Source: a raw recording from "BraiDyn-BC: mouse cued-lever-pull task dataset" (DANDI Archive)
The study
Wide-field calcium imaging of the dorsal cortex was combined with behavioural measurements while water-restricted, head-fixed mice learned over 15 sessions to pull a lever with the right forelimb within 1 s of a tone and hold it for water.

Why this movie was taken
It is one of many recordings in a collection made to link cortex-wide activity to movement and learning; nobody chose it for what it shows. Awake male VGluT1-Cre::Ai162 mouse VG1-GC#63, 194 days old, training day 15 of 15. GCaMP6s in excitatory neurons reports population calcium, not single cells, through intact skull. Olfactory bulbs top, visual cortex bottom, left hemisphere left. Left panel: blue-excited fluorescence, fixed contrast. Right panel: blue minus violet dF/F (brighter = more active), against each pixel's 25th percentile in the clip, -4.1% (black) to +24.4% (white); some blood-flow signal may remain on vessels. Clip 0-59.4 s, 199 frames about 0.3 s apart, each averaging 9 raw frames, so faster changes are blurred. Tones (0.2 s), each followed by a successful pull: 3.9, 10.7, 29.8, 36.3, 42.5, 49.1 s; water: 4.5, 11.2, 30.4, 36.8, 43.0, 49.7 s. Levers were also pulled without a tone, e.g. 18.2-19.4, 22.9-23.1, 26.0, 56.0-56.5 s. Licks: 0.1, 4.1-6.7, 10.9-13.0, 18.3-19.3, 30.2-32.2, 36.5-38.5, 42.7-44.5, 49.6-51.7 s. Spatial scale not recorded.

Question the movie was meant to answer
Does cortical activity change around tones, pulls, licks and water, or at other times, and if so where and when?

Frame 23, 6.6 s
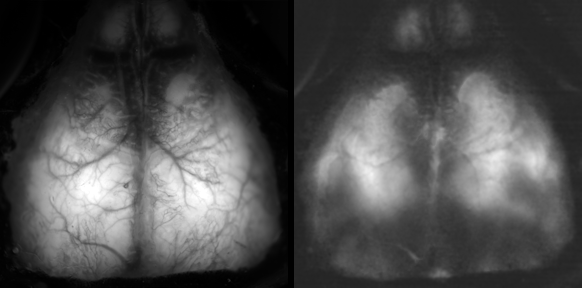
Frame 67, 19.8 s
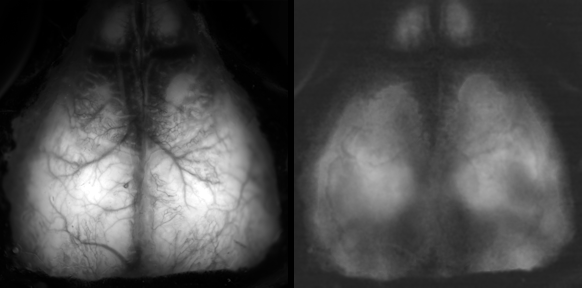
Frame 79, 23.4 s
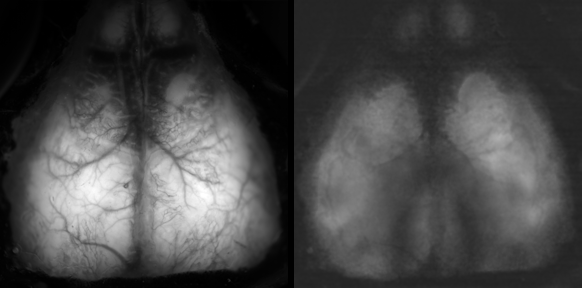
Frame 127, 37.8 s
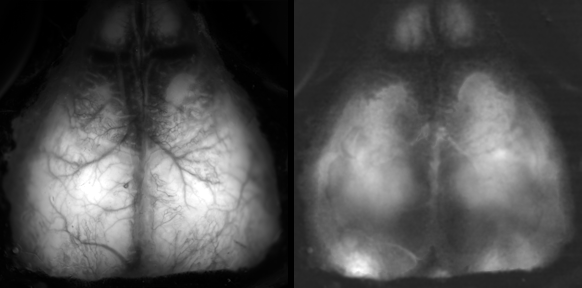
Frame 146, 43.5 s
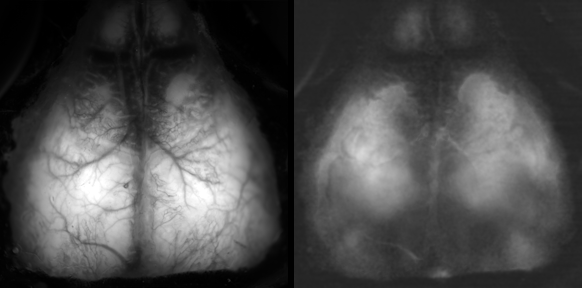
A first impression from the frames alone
Two compact, mirror-image troughs open in body-map cortex while medial frontal and visual foci rise. Seen in frames: at 28.8 s a well-bounded dark patch sits in medial parietal cortex on each side, while paired medial frontal and posterior foci are raised. A shallower version is present at 3.3 s with the left visual flare. The preceding 26.0 s event did not strongly recruit medial parietal cortex, so a simple rebound from strong local activity does not explain it well. Inference: limb or trunk input, or excitatory spiking, may be selectively withdrawn during attentive stillness, by local inhibition or lost sensory drive. Alternatives: a local blood-volume increase, or a high 25th-percentile baseline in this often active area.

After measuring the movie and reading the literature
Resting body-map areas left dark as neighbours brighten
In all six recordings (four mice), a small area on each side of the cortex that is busy during movement sometimes sat at its resting low while surrounding areas brightened, and the blood-flow correction made this hollow look about twice as deep in the frames first noticed.

The tests this claim needs most could not be run: measured violet fluorescence, hindlimb or trunk video, and spiking or inhibition. What follows is about population signal only.

While the mouse was still before the 29.8 s tone, two rounded areas in medial parietal cortex stayed dark while medial frontal, midline posterior and visual spots brightened. The order matters. After the uncued pull at 26.0 s nearly all dorsal cortex fell below baseline by 27.3 s. From 28.5 s most areas recovered; the two patches did not. They were left behind rather than newly opened.

They were not unusually low: the same patches reached -3.0 and -3.7% in two other rests, although clipping hides the true minimum here. Their signal follows body movement in all six movies (r 0.78-0.92), as expected for a limb or trunk field. That label is inferred from position.

Blood flow contributes. Blue fluorescence alone shows the patches at about -1.4% against about -3% after correction, and the violet signal implied by the two panels is raised there. Blue keeps the contrast in 80-100% of trough frames in each movie, so the artefact is partial. The one-to-one subtraction used for this movie, unlike the authors' regression, may exaggerate it.

The pattern occurs in six of six movies, four mice, in 88 frames; medial frontal cortex was above zero in 76. A scan of mirrored positions peaked at or near this pair in every movie. It is occasional: 23 of 50 gaps between pulls.

Does it precede action? Pooled, 42 of 57 trough frames fell in the last 0.9 s before a pull, against 24 expected. But the effect weakened to p=0.09 once the first 2.4 s after a pull were removed, vanished in blue alone (p=0.66), and was not significant for low patch level alone (p=0.16). One mouse showed 1 of 6. The simplest inference is that neighbours rise before pulls while the patch simply rests. Selective withdrawal is not supported, though these small tests cannot exclude it.

The source paper, in passages read, does not report the pattern; Fig. 7c was not available. A negative phase before self-initiated pulls, with less movement and informative limb cortex, is published (PMC9671502), as is local suppression beside frontal excitation (PMC8285666). Only the compact spatial form and its partial haemodynamic origin remain as new.

Conclusion: a real, repeatable spatial pattern with an ordinary likely cause: a movement area at its resting floor, deepened by blood-volume correction.

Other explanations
(1) Active, selective withdrawal (local inhibition or lost limb drive) during attentive or preparatory stillness. For: compact troughs pooled cluster in the last 0.9 s before pulls (42 of 57, p=0.0003); patch falls from -1.2 to -0.3 s before 11/15, 11/13, 11/13, 6/9, 3/4, 3/3 uncued pulls. Against: that fall includes decay from the last bout; restricted to frames at least about 2.4 s after the last pull the clustering is not significant (20 of 27, null 17.3, p=0.09) and in blue alone it is absent (10 of 16, null 10.1, p=0.66); low patch level alone does not cluster (p=0.16); late troughs occurred in only 20 of 50 gaps; one mouse is opposite (1 of 6) and two movies are not significant alone. Cued pulls showed a fall in patch signal in only 8 of 18 (3/6, 1/1, 1/6, 0/2, 2/3, 0/3... summed from a check: 7 of 21). About 0.07.
(2) Haemodynamic artefact only. For: about half the depth. Against: blue centre is below surround on both sides in 80-100% of trough frames per movie, r 0.89-0.98 with corrected contrast. About 0.08. The movie subtracts violet one-to-one; the authors regress.
(3) Baseline/display effect only. For: patch above 5% in 48% of frames, clipping in frames 92-94 and 100. Against: patch-surround contrast and compact shape vary between rests. Explains the negative sign, not the pattern. About 0.05.
(4) Local rebound. The 26.0 s event reached +4 to +5% in the patches, so the first reader's point stands; the dip at 27.3 s was widespread.
(5) Motion, bleaching, splice: bilateral, fixed in place and repeated in 6 of 6 movies with a flat off-brain ROI; very unlikely.

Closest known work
Nearest: PMC9671502 (opened in passages), self-initiated lever pulls in head-fixed mice, widefield GCaMP. Same: a negative ('inhibitory') phase from about -5 s before rewarded pulls, less body movement beforehand, somatosensory-limb cortex most informative. Differs: region-averaged signals, no haemodynamic correction, no cue, 15 s lockout. Left as new: only the spatial form (compact bilateral patch with frontal/midline rise) and its partial haemodynamic origin in two-colour data.
PMC8285666 (opened in passages): orofacial sensorimotor cortex transiently suppressed while secondary motor cortex is excited, with causal and spiking tests. Differs: body part, sensory trigger.
PMC12119086 (opened in passages): blood-volume changes alter apparent fluorescence; isosbestic correction can be hard to implement accurately. Same artefact class.
PMC12871110 (listed by search, a check, not opened): not compared.

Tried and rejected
Special depth: rejected. Pure violet artefact: rejected. Unique to this clip: rejected. My own pre-pull idea: 42 of 57 frames pooled, but after removing the first 2.4 s after a pull p=0.09, blue alone p=0.66, patch level alone p=0.16; one mouse 1 of 6. Not kept as a claim. Time-matched table: trough proportion higher near pulls in 5 of 5 bins, but mean contrast barely differs beyond 2.5 s (-0.93 vs -0.64, -1.69 vs -1.46, -1.49 vs -1.44), the 4-8 s bin has 2 near frames, with patch level higher near pulls (4.1 vs 2.5) and weaker blue contrast (-0.54 vs -1.02). Frames in a gap are not independent; shifts treat them as exchangeable; the hypothesis came from the same data. ROIs were placed by eye, later supported by the grid. Load is known only as 2-s means, so stillness could not be matched. Averaging 9 raw frames can blur onset order by 0.3 s but not create fixed paired patches; clipping hides minimum depth; the 25th-percentile zero makes rest look negative.

